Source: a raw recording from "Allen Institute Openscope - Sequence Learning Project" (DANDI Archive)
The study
Head-fixed mice on a running wheel passively watched three 2 s natural movie clips (A, B, C) while two-photon microscopy imaged four visual cortical areas at two depths each. Sessions before, during and after training on a fixed A-B-C sequence were collected to ask whether cortical neurons come to predict a learned sequence, and whether this is common to several areas.

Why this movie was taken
It is one excerpt of many recordings, not chosen for its content. Awake female mouse 687158 (127 days; Cux2-CreERT2;Camk2a-tTA;Ai93) has GCaMP6f, brighter when a cell fires, in upper-layer excitatory neurons. Primary visual cortex, 259 µm deep, 63 min into its first recorded training session, in the random-order block after 500 A-B-C repeats. Left: fluorescence. Right: dF/F against each pixel's median in this clip, 0 to +33%; flickering speckle is noise. 142 frames over 59.33 s (about 0.42 s apart), 4 raw frames averaged each; 1.19 µm pixels; motion-corrected, smoothed. Running speed 0. Onsets (s): grey 0.8, 10.8, 16.8, 22.9, 24.9, 46.9, 50.9; A 6.8, 18.9, 20.9, 28.9, 34.9, 36.9, 40.9, 58.9; B 4.8, 12.8, 30.9, 38.9, 42.9, 48.9; C 2.8, 8.8, 14.8, 26.9, 32.9, 44.9, 52.9, 54.9, 56.9. Grey also precedes 0.8 s.

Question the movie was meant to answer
Does fluorescence in this field change during the clips and grey screens, where, and is any change related to particular stimuli?

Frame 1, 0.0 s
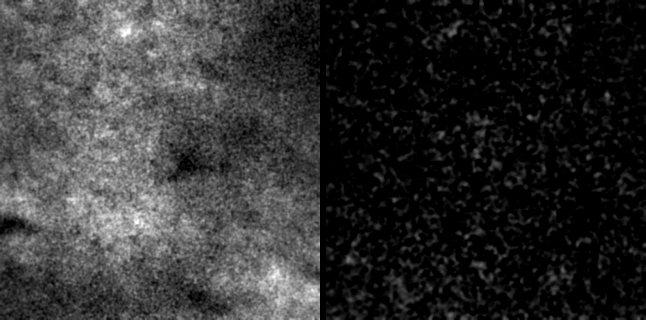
These are excitatory neurons of the upper layers in primary visual cortex of an awake, stationary mouse, with GCaMP6f filling their somata and processes. When such a cell fires, calcium enters through voltage-gated channels and binds the sensor, which brightens within about a hundred milliseconds and fades over several hundred, so a brief burst should span only one or a few of these averaged frames. In mouse V1 generally, thalamic and recurrent cortical input drives sparse subsets of these cells when a movie contains features they prefer, while inhibition keeps most neighbours quiet. The experiment asks whether 500 A-B-C repeats have changed that code; random order now separates responses to a clip itself from those that depend on what preceded it.

At this moment the screen is grey and the network shows no clear activation. Baseline GCaMP6f forms a diffuse haze, probably mostly dendrites and axons of neuropil with few distinct somata, broken by dark gaps that are likely blood vessels or their shadows. The dF/F shows only faint, scattered speckle, with no soma-sized transient standing out. That does not prove silence: isolated spikes could easily be lost in this noise, and already steady activity would be absorbed into the median baseline.

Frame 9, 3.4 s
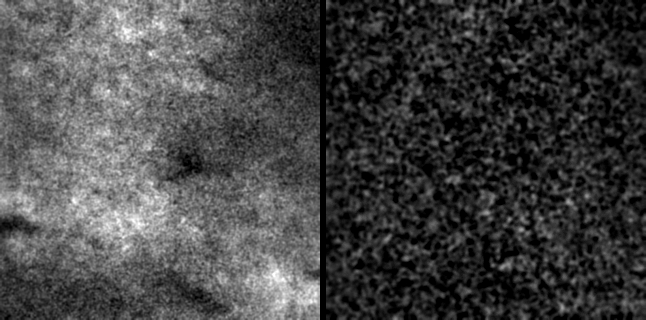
Upper-layer cells show brief, scattered activity during grey, then the neuropil brightens diffusely after clip C begins. At 1.3 s a strong transient appears at the upper border, with smaller spots just below it and beside the left vessel-like gap. At 1.7 s an already bright, probably somatic, structure near the top brightens. These have faded by 2.1 s, and another site in the left half fires for a single frame at 2.5 s, which suits short bursts; the tissue barely shifts sideways here, so motion is an unlikely cause. Because grey followed grey at 0.8 s, no clip started or ended then, so this activity is probably spontaneous.

C starts at 2.8 s. The field is still dim at 2.9 s, but by 3.4 s the neuropil is raised about 5% across all parts of the field alike, without a distinct soma. The timing fits visual input driving many dendrites and axons weakly together. However, a milder field-wide rise of 2 to 3% occurred during grey, so a state fluctuation or slight axial motion remains possible, and one presentation cannot establish a C response.

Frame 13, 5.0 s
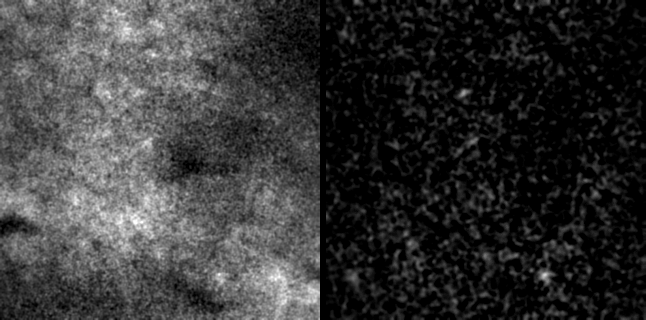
While clip C plays on, the neuropil of the upper layers stays weakly active and a few neurons or their processes brighten one after another. The diffuse rise dips at 3.8 s, then holds at nearly 4% above baseline at 4.2 and 4.6 s, strongest in the lower half of the field, and falls to about 1% only at 5.0 s, just after C has given way to B. A response lasting most of the clip would look like this, so visual drive remains a reasonable reading, though a single presentation cannot separate it from a change in brain state.

Compact transients ride on this. One in the lower right lasts a single frame at 3.8 s. A stronger one between the lower vessel-like gap and the bright lower neuropil holds its place at 4.2 and 4.6 s, then is gone, as a short burst with GCaMP6f decay would be. Another, in the upper half, spans 4.6 and 5.0 s. It began before B's onset at 4.8 s, so B cannot have triggered it.

At 5.0 s a different spot appears in the lower part of the field, along with a faint streak beside the central gap, possibly a dendrite. Only 0.2 s after B began, neither can be assigned to B over late C or spontaneous firing.

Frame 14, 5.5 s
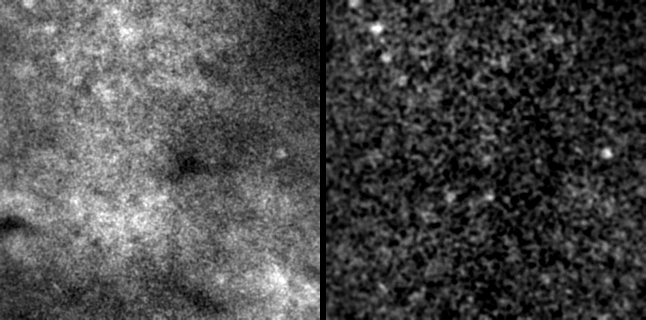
About 0.7 s into clip B, the upper-layer network becomes more active in two ways: a small set of neurons or processes brightens together, and the surrounding neuropil rises by about 6% across the field, its highest level so far. The strongest compact transients are one right of the central gap and a loose row of about four descending from the upper left corner. Several also appear as new bright points in the raw fluorescence, so they are probably real calcium signals. The row could be separate cells or parts of one process crossing the plane. Two fainter spots lie below and left of the central gap.

The spots and streak seen at 5.0 s have faded, as expected for brief bursts, so a different set is now active. The diffuse rise comes at about the same delay as the one after C, which supports a response of many dendrites and axons to clip onset. In other work, neuropil in these layers of mouse V1 is visually driven and responds more reliably than neighbouring somata [PMC5519560]. The smaller rise during grey still leaves state fluctuation or axial motion possible, and B needs repeats.

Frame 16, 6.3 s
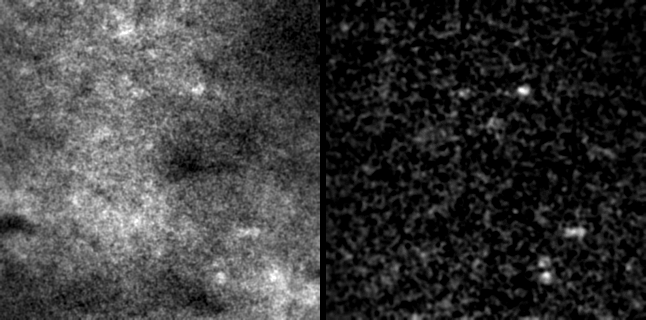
Activity in the upper-layer network passes largely to a new set of neurons or processes while clip B continues, and the neuropil activation subsides. Of the earlier set, the transient right of the central gap outlasts the others, holding at 5.9 s before disappearing by 6.3 s; the upper-left row is almost gone by 5.9 s. At 5.9 s, 1.1 s into B, a small site near the lower right corner fires, and a short horizontal streak appears above the bright lower neuropil and persists, probably a stretch of dendrite lying in the plane or two neighbouring structures. By 6.3 s these are joined by a compact transient above the central gap and a close pair beside the bright lower neuropil, all visible in the raw fluorescence. One of that pair sits where a spot lit up at 5.0 s, so the same cell or process probably fired twice.

The neuropil stays near 6% above baseline at 5.9 s, strongest in the lower half of the field, then drops to about 2% at 1.5 s into B. This is earlier in the clip than the fall that followed C, as different movie content might produce, though state or motion could also contribute. The staggered spots might follow successive movie features, but spontaneous firing would look alike until B repeats.

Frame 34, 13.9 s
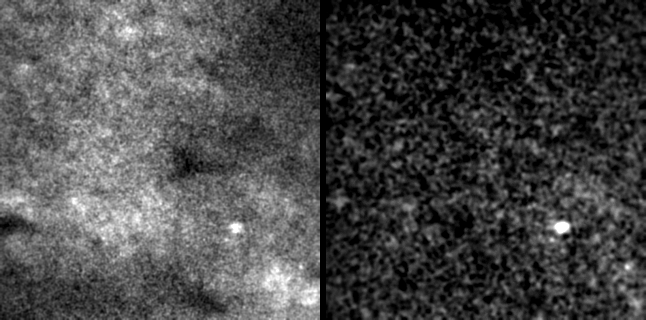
Activity in the upper-layer network stays sparse and shifts between clips, while its neuropil dips during grey and rises again in clip B. About 0.8 s into A, two neurons or processes near the top brighten strongly, with weaker spots on the left. The brightest of them and one beside the left vessel-like gap stay active for more than a second, too long for one brief burst. The surrounding neuropil hardly rises, so a field-wide response does not follow every clip onset. The field is quiet as C starts, and only a weak rise, slightly stronger toward the lower right, is present 1.3 s into it. At 11.4 and 12.6 s, in grey, dF/F is very low, consistent with reduced visual drive.

B gives its first repeat here. At 13.9 s, 1.1 s in, the neuropil is raised by more than 5% and one soma-sized transient is intense. The diffuse rise recurs at a latency similar to the first B, strengthening the case for visual drive, though state or motion remains possible. The intense transient lies about 13 µm from the earlier B streak, so it is probably a neighbouring cell. The small site near the lower right corner that fired 1.1 s into the first B fires again now at the same moment of the clip, the first local response to repeat with B. Most other spots from that presentation do not return, so single-trial firing is variable.

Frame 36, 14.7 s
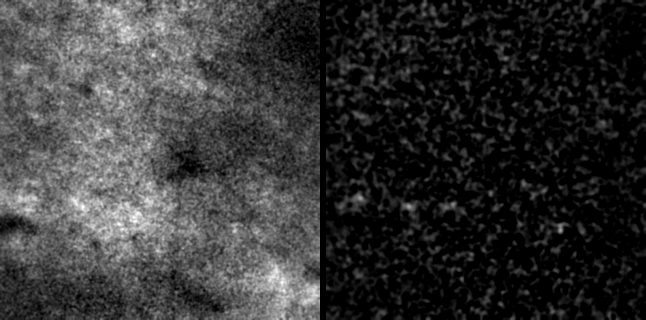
Both parts of the activity seen during B, the intense local transient and the broad neuropil rise, shut down before the clip ends. The transient still holds its place at 14.3 s, slightly smaller, then is nearly gone at 14.7 s, leaving a faint trace. This fits a neuron or process whose burst ended and whose calcium was cleared within GCaMP6f's decay time; display saturation hides the true peak.

The neuropil weakens to about 4% above baseline at 14.3 s and to about 1% by 14.7 s, 1.9 s into B. The first B also faded late in the clip, so a response confined to the earlier part of B gains support, perhaps through adaptation, inhibition or changing movie content. The tissue stays in register through the fall, so nothing here points to motion as its cause.

A spot left of the central gap appears only at 14.3 s, a site at the lower right corner that was already faintly active at 13.9 s persists into that frame, and three faint ones at lower left remain at 14.7 s. C has not yet started, so it triggered none of this.

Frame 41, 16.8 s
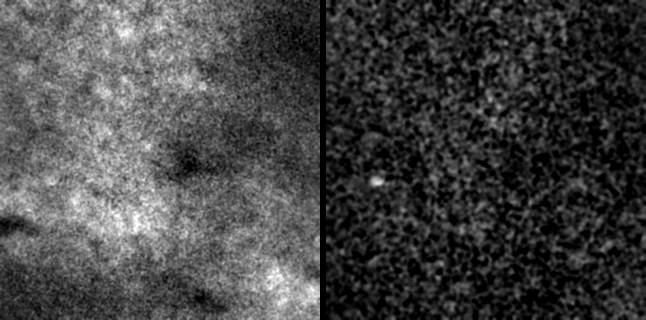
Clip C, in its third presentation here, recruits upper-layer neurons or processes in brief, separate bursts, and the weak neuropil activation comes only near its end. At 15.1 s, 0.3 s in, a few faint spots are present. By 15.6 s the strongest transient so far in this presentation lights up near the upper left corner, also visible in the raw fluorescence, and only a trace remains at 16.0 s, as expected for a short burst. A weaker site left of the central gap, which had already fired at 14.3 s during B, brightens at 15.6 s, is gone at 16.0 s and returns in the same place at 16.4 s, so the same cell or process probably fires repeatedly and is not tied to either clip.

The neuropil stays near baseline for the first 1.2 s, then rises broadly to about 4% at 16.4 s and 5% at 16.8 s, when another compact transient appears on the left. Grey begins only at 16.8 s, so it did not start this rise. The first C was also still raised at this late phase and the second reached its weak maximum at 1.3 s, so a late component may be the more repeatable part of C's response, whereas the early rise seen in the first C is not. Changing brain state remains an alternative.

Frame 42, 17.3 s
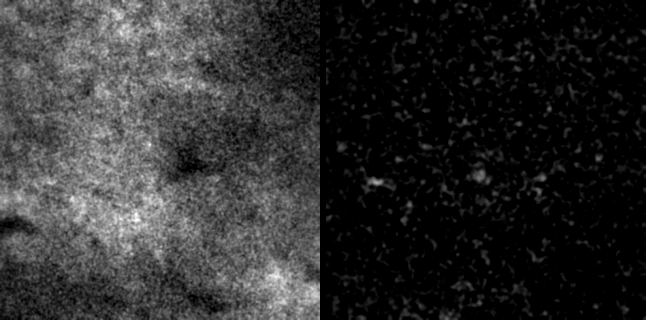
The upper-layer network drops to low activity within half a second of the switch to grey, while one local calcium signal outlasts the fall. The neuropil, raised broadly at the end of C, is now low across nearly the whole field. This matches the low values in the previous grey period and suggests that losing the clip removes drive from many dendrites and axons at once. The speed is within GCaMP6f's decay, but such a uniform fall could also include a state change or slight axial motion.

The transient on the left stays in place, dimmer and now drawn out to the right, as expected if its burst has ended and calcium is clearing, perhaps along a short process. A rounder, weaker patch appears left of the central gap, some 80 µm from the site that fired repeatedly during C and so a different structure. It could be a small soma, firing spontaneously or to the clip's offset; one grey onset cannot separate these.

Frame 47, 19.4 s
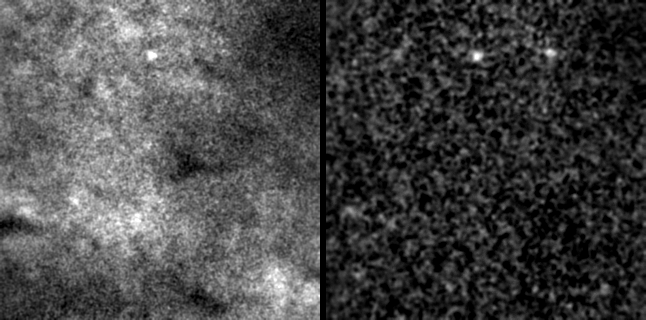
The upper-layer network falls to its quietest level so far during grey, then reactivates within half a second of clip A. The two local signals left at 17.3 s are gone by 17.7 s, as expected when bursts end and calcium clears. The neuropil sinks further, to about 4% below its median, and stays there through 18.5 s, so the low state lasts for most of the grey screen, supporting loss of visual drive, though a coincident state change remains possible.

A faint rise, mainly on the right, appears in the averaged frame at A's onset. By 19.4 s the neuropil is raised by about 5% across the field and two compact transients light up near the top, the left one clearly in raw fluorescence too. They are not the two sites that brightened near the top during the first A: one lies about 10 µm from its nearest counterpart and the other about 75 µm away. Neighbouring cells may thus take part on different presentations. The first A, which followed B, lacked this diffuse rise; the step from grey may therefore matter more than A itself, with axial motion still possible.

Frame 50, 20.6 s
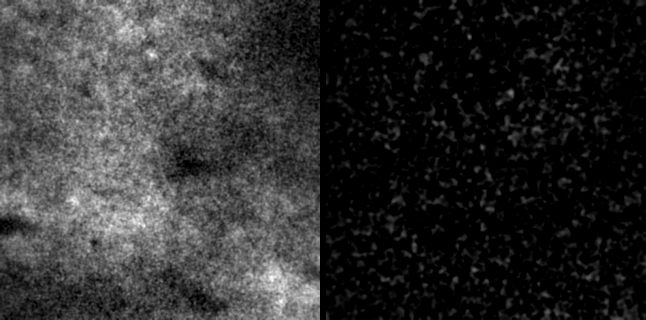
The upper-layer network's response during A is short: different small sites fire one after another, and then the neuropil falls back to about baseline before the clip ends. The two transients near the top are gone by 19.8 s, as expected for brief bursts. The neuropil is still raised by about 4% then, and a new spot lights up in the lower left. By 20.2 s that spot has faded and others replace it, the strongest above the central gap, with weaker ones below it and toward the lower right. Only a faint trace of the strongest remains at 20.6 s.

By then, 1.7 s into A, neuropil fluorescence is about 1% below its median across the field. The late fall resembles those in both B presentations, and adaptation, inhibition or weaker late-clip drive could produce it. It does not reach the 4% below median of the preceding grey screen, so the deepest quiet still belongs to grey and fits loss of visual drive.

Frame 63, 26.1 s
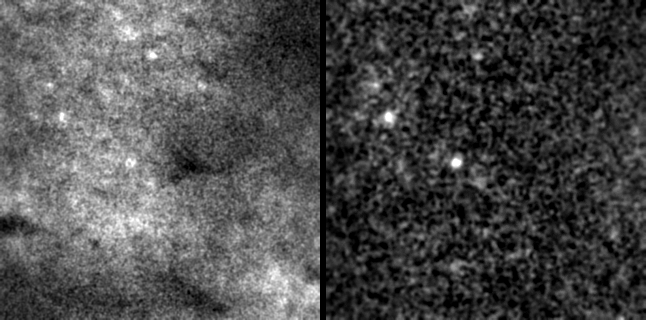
Upper-layer activity falls in grey and then returns while the screen is still grey, so neither the neuropil rise nor strong local firing needs a clip. During the second consecutive A, the neuropil is raised at 21.5 s, mainly in the upper left, with one compact transient. At 21.9 s, 1.0 s into A, an intense transient lights up at the upper border, at a site that also fired about 1.2 s into the first A, so this cell may respond to a particular moment of A. By 22.3 s it has faded and others light up near the top. Because A followed A here, this weakens my suggestion that the step from grey matters more than the clip.

After the switch to grey, dF/F is very low at 23.6 and 24.4 s apart from isolated spots. It recovers partly by 25.2 s, then to about 6% above baseline across the field by 26.1 s, before C begins. Spontaneous recurrent activity or a change in brain state could do this, with axial motion still possible. A site on the left brightens further between 25.2 and 26.1 s, suggesting continued or repeated firing. A new transient left of the central gap looks ring-shaped in raw fluorescence, so it is probably a soma whose nucleus excludes the sensor.

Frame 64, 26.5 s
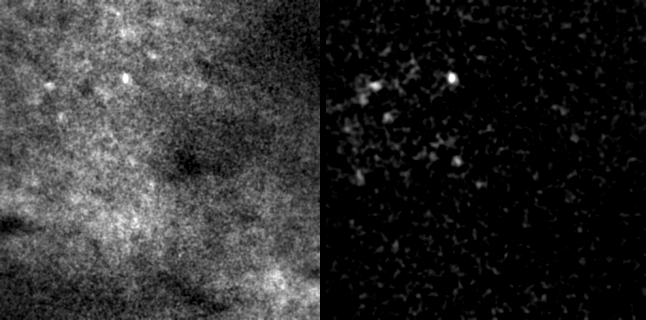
The upper-layer network drops back to low activity within one frame while the screen stays grey, and local firing passes to other cells or processes. With no clip starting or ending, this neuropil fall, from 6% above to 1.5% below the median, needs another cause: probably the end of a brief spontaneous active state. In mouse V1 generally, stimulus-independent neuropil fluctuations are coherent over at least 200 µm [PMC5519560], which suits a fall across this whole field. The central gap looks less dark relative to its surroundings, as expected when the tissue around an unlabelled vessel dims, and the firing cells stay in place, so a large axial shift is unlikely, though a small one cannot be excluded. A weak remnant persists mainly in the upper left, so the fall is not perfectly uniform.

The probable soma left of the central gap and the site on the left both dim in place, as expected when bursts end and GCaMP6f releases calcium. Meanwhile a new compact transient ignites above them, bright in raw fluorescence too, and a site near the left edge that was faint at 26.1 s strengthens, with a weaker patch beside it. These cells fire against falling neuropil, so local bursts can be decoupled from the diffuse signal. C starts only at 26.9 s, so it triggered none of this.

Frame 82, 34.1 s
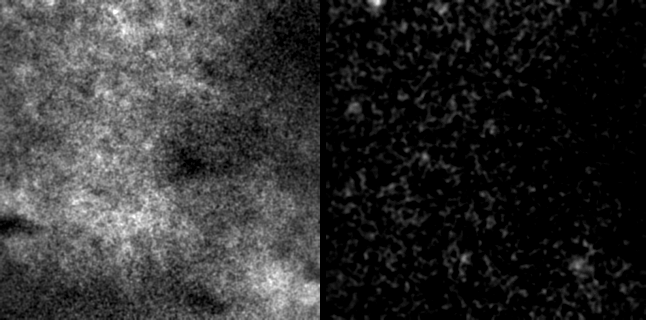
The upper-layer network re-enters its weakly active state during clip C, drops late in A and rises again during B, while local bursts pass between cells or processes. At 27.8 s, 0.9 s into C, the neuropil is raised broadly, and it stays 2 to 3% above baseline as C gives way to A. By 30.3 s, 1.4 s into A, it is low on the right and still falling, resembling the late fall in an earlier A.

At 31.6 s, 0.7 s into B, the neuropil is up again and an intense transient sits left of the central gap. All three B presentations now show a rise about 0.7 to 1.1 s in, so visual drive gains support, although C can show one too. Several sites fire together at 32.0 s, among them the small one near the lower right corner, which has now fired about 1 s into each of the three B clips and so probably responds to a feature shown there.

At 32.8 s the rise has partly faded and two strong sites fire on the left, one cut by the border. An intense transient at the upper border peaks at 33.7 s, in C. By 34.1 s the pair on the left has nearly gone, and neuropil is near baseline 1.2 s into C, so C's diffuse response remains variable. State changes remain possible.

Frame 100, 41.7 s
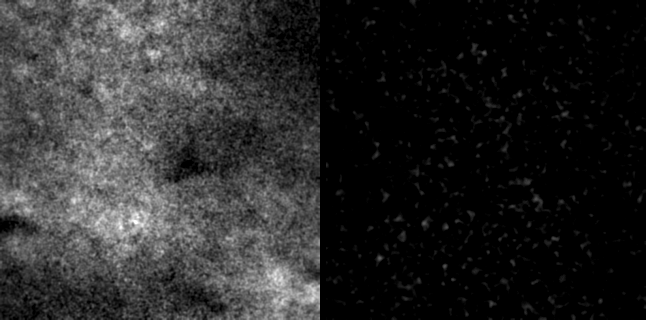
The upper-layer network is mostly quiet through three A presentations but activates broadly during the intervening B, while sparse cells or processes fire throughout. Neuropil lies below its median for most of the first two A clips and reaches its lowest levels, about 5% below, near the end of each. From there it climbs about 6% in B, to just above the median at 40.0 and 40.4 s, 1.1 to 1.5 s in, has dropped again by 40.8 s, before B ends, and stays low in the third A. All four B presentations now show a rise that peaks 0.7 to 1.5 s in and is gone or fading by the clip's end, favouring visual drive over chance state changes.

A bright site in the lower neuropil is weakly active at 35.3 and 36.6 s, during A, then fires intensely in B from 39.6 to 40.8 s, so it may prefer B but is not exclusive to it. The site right of the central gap that fired in the first B is active again at 36.6 and 37.0 s, from the end of one A into the next, so it responds to more than one clip. Two top sites active as the first A begins peak at 35.3 s. An intense one on the left at 37.5 and 37.9 s, perhaps with an attached process, also fired at the same early phase of the A at 28.9 s. Local firing to A is thus unreliable from trial to trial, but not without repeats.

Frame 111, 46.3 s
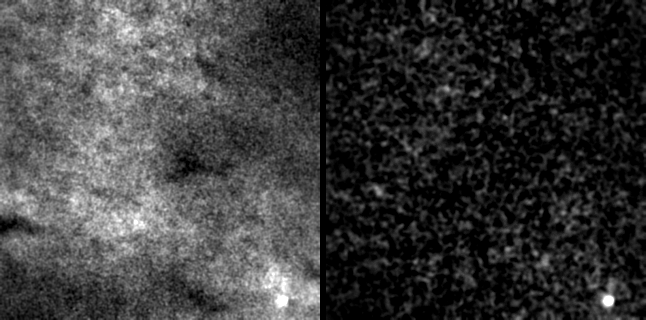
The upper-layer network switches on in B, shuts down, and switches on again in C, each time with different local firing. Neuropil is low late in A and still slightly below its median 0.4 s into B; by 43.8 s, 0.9 s in, it is raised broadly, with strong transients in two upper-left sites, above the central gap and in the bright lower neuropil. This fifth B again shows a rise, favouring visual drive. The lower site also fired strongly in the previous B, so a B preference gains support. One of the upper-left sites lies where a member of the descending row fired at the same phase of the first B, so it probably responds to that part of the clip too.

By 44.6 s those bursts have largely decayed and weaker sites appear toward the lower right. Neuropil is about 4% below its median 0.5 s into C, then nearly 3% above it at 1.4 s, with an intense, round, probably somatic transient near the lower right corner. C's response thus seems later and more variable than B's. The cells and vessel-like gaps stay in register here, so there is no sign of the large brain movement that could mimic these diffuse changes.

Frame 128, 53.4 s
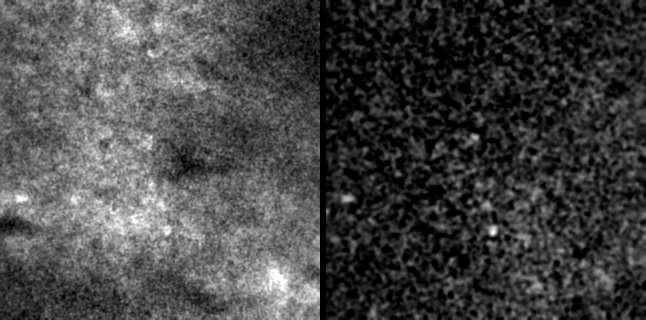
The upper-layer network again activates broadly in B, but it also partly reactivates late in both grey screens. At 47.5 s, 0.6 s into grey, neuropil is low while one site left of the central gap and another near the lower right corner fire strongly. The latter lies about 20 µm from the site active at 46.3 s, so it is probably a different cell, and it stays bright to 48.8 s, too long for one brief burst. About seven scattered sites are active by then, essentially before B could drive them, so probably spontaneously. One of them, in the upper half, had fired late in an earlier B and fires again late in this one, so a cell that responds to B can also be active without a clip.

At 49.7 s, 0.8 s into B, neuropil is raised by nearly 4%, most on the right, and three sites fire. The one right of the central gap also fired 0.7 s into the first B, so this response returns at the same moment of the clip, although the same cell was active around A too. All six B presentations now show a neuropil rise. The lower-neuropil site is not prominent, weakening its proposed B preference. Neuropil is slightly below its median by 50.9 s, as B ends, then recovers in grey to about 3% above it by 52.6 s, with several sites active. The level of 5% reached 0.5 s into C may therefore partly continue spontaneous or state-related activity.

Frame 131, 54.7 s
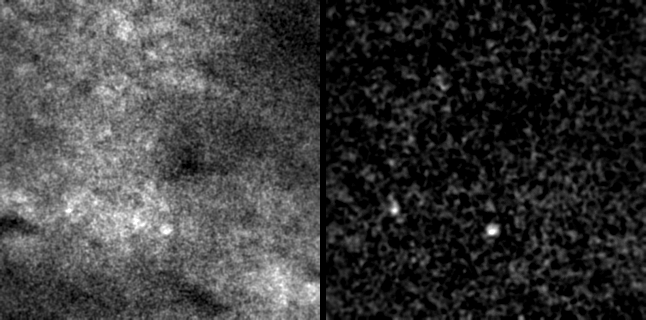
The upper-layer network settles slowly from its diffuse active state during clip C, while one local site fires again and others burst briefly around it. Neuropil eases from about 5% above baseline at 53.4 s to 2.5% at 54.7 s, 1.8 s into C, with the remnant strongest in the lower half. It is still raised as the clip ends, unlike the falls to baseline or below that ended most B and A presentations. Sustained drive late in C, which earlier C presentations also hinted at, or a slowly fading brain state fits best.

A site below the central gap, moderately active at 53.4 s, dims through 54.3 s, then becomes intense and round at 54.7 s. It holds its place, is soma-sized and is clear in raw fluorescence, so the same cell probably fired a second, stronger burst. It lies nearly 40 µm from the lower-neuropil site active in B, so it is a different cell and says nothing about that site's preference.

A site above and left of the gap peaks at 53.9 s and is gone by 54.3 s. Others, near the upper corners, appear for one frame each, consistent with sparse, brief firing.

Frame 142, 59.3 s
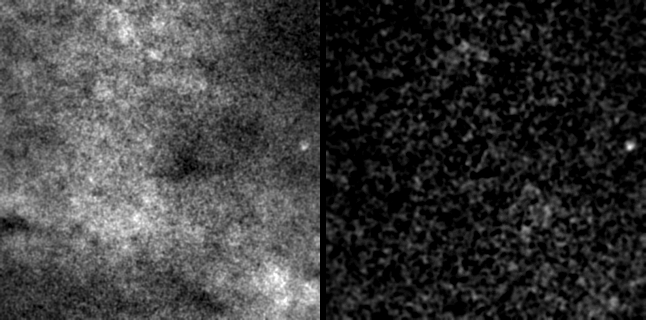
The upper-layer network stays near baseline through two further C presentations in a row, while single cells or processes take turns firing. Neuropil is slightly below or at its median 0.6 s into the second C and 0.7 s into the third, with a rise of about 2% between them, late in the second C and just after its end. This argues against a reliable early response to C, though adaptation to repeated C or a low-activity brain state could also suppress it.

A new site about 30 µm from the one active at 54.7 s fires intensely at 55.5 s, is weaker but present from 56.4 to 57.2 s, and is gone by 57.6 s. That outlasts one brief burst, so it probably fired repeatedly. Another cell, in the upper half, fires 1.1 s into the second C and again 1.2 s into the third, as a response to one moment of the clip would. The close pair toward the lower right at 56.4 s occupies the place of the streak seen in the first B, so that structure is not exclusive to B.

A probable soma near the right edge is bright at 58.5 s, peaks at 58.9 s and is decaying in place by 59.3 s; A began at 58.9 s, so it did not trigger this. In this clip, B has the most consistent neuropil rise, and a few local sites recur at a fixed moment of one clip, amid firing that mostly varies from trial to trial.

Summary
Excitatory upper-layer neurons in V1 receive thalamic and cortical input. When they fire, calcium enters and GCaMP6f brightens, so compact transients, mostly about 7 to 13 µm wide, report probable somata or processes, and the diffuse signal reports mostly neuropil. Over 59 s the mouse sat still, and activity had two partly independent parts. Sparse local bursts passed between sites, mostly within one or a few frames: an intense one in B at 13.9 s, two near the top in A at 19.4 s, others in grey at 26.1 and 47.5 s. A few sites stayed active or fired again (47.5–48.8 s, 53.4–54.7 s), and a few returned at the same moment of one clip. The neuropil moved within about 5% below and 6% above its median across the field, typically within a second or two. It rose and fell within every B presentation, tended to sink late in A, was variable and often late in C, and was low in the first second after each switch from a clip to grey (11.4, 17.7, 23.6, 47.5, 51.3 s). It could recover while the screen stayed grey (26.1, 48.8, 52.6 s) and collapsed without a stimulus change at 26.5 s.

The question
Largely answered for this field. Fluorescence changes during clips and grey, as scattered compact transients and as a weak, field-wide neuropil signal, and part of both is tied to the stimuli. The clearest relation is to B: neuropil rises about 3 to 6%, peaks 0.7 to 1.5 s in and is falling or gone by the clip's end in all six presentations (5.5, 13.9, 31.6–32.0, 40.4, 43.8, 49.7 s), a hump unlikely to arise if clip labels were shuffled (p about 0.002). In this field four days later, in the same resting mouse, the average rises in B, lows in grey and late course in C had similar shapes. They were not all repeated in a session the day before, when the mouse ran. Local firing is mostly unreliable from trial to trial, yet presentations of the same clip resemble each other more than different clips do. One site fired about 1 s into the first three B clips (5.9, 13.9, 32.0 s), another near the upper border about 1 s into A (8.0, 21.9 s), another 1.1 s into two C clips (56.0, 58.1 s); one right of the central gap fired early in two B clips (5.5, 49.7 s) but also around A (37.0 s). Such sparse, precisely timed but inconstant episodes are typical of V1 cells during natural movies [PMC8397750]. B's rise was about the same after A, the trained order, as after C or grey, so this excerpt shows no sign of sequence prediction; with six B clips and no pre-training comparison it cannot rule out learning.

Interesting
1. The neuropil switched on and off without a stimulus change (26.1 to 26.5 s). This could be a brief spontaneous cortical state in a resting mouse. The change was visible, and lateral motion does not explain it, because the firing cells stayed in place and field brightness did not follow image shifts; a small axial shift cannot be excluded. Pupil size, face video, local field potential and a calcium-independent reference channel would separate state from motion.

2. Neuropil followed a different time course in each clip: a mid-clip hump in B (fading by 14.7 s), a late fall in A (20.6, 36.6, 38.7 s) and often a late rise in C (16.4, 46.3 s). Movie content, adaptation or inhibition could cause this. I am fairly sure for B, less so for A and C. Averaging many repeats, and playing clips reversed or lengthened, would test it.

3. Local bursts persisted or began while neuropil was low (26.5 s, 47.5 s, 55.5 s), although overall more sites fired when neuropil was high. Sparse output may therefore be partly decoupled from the pooled input and local signalling in neuropil. I am fairly sure of the dissociation, less of its meaning. Segmenting somata, subtracting neuropil and correlating the two across the full session would test it; simultaneous cell-attached recording would confirm spikes.

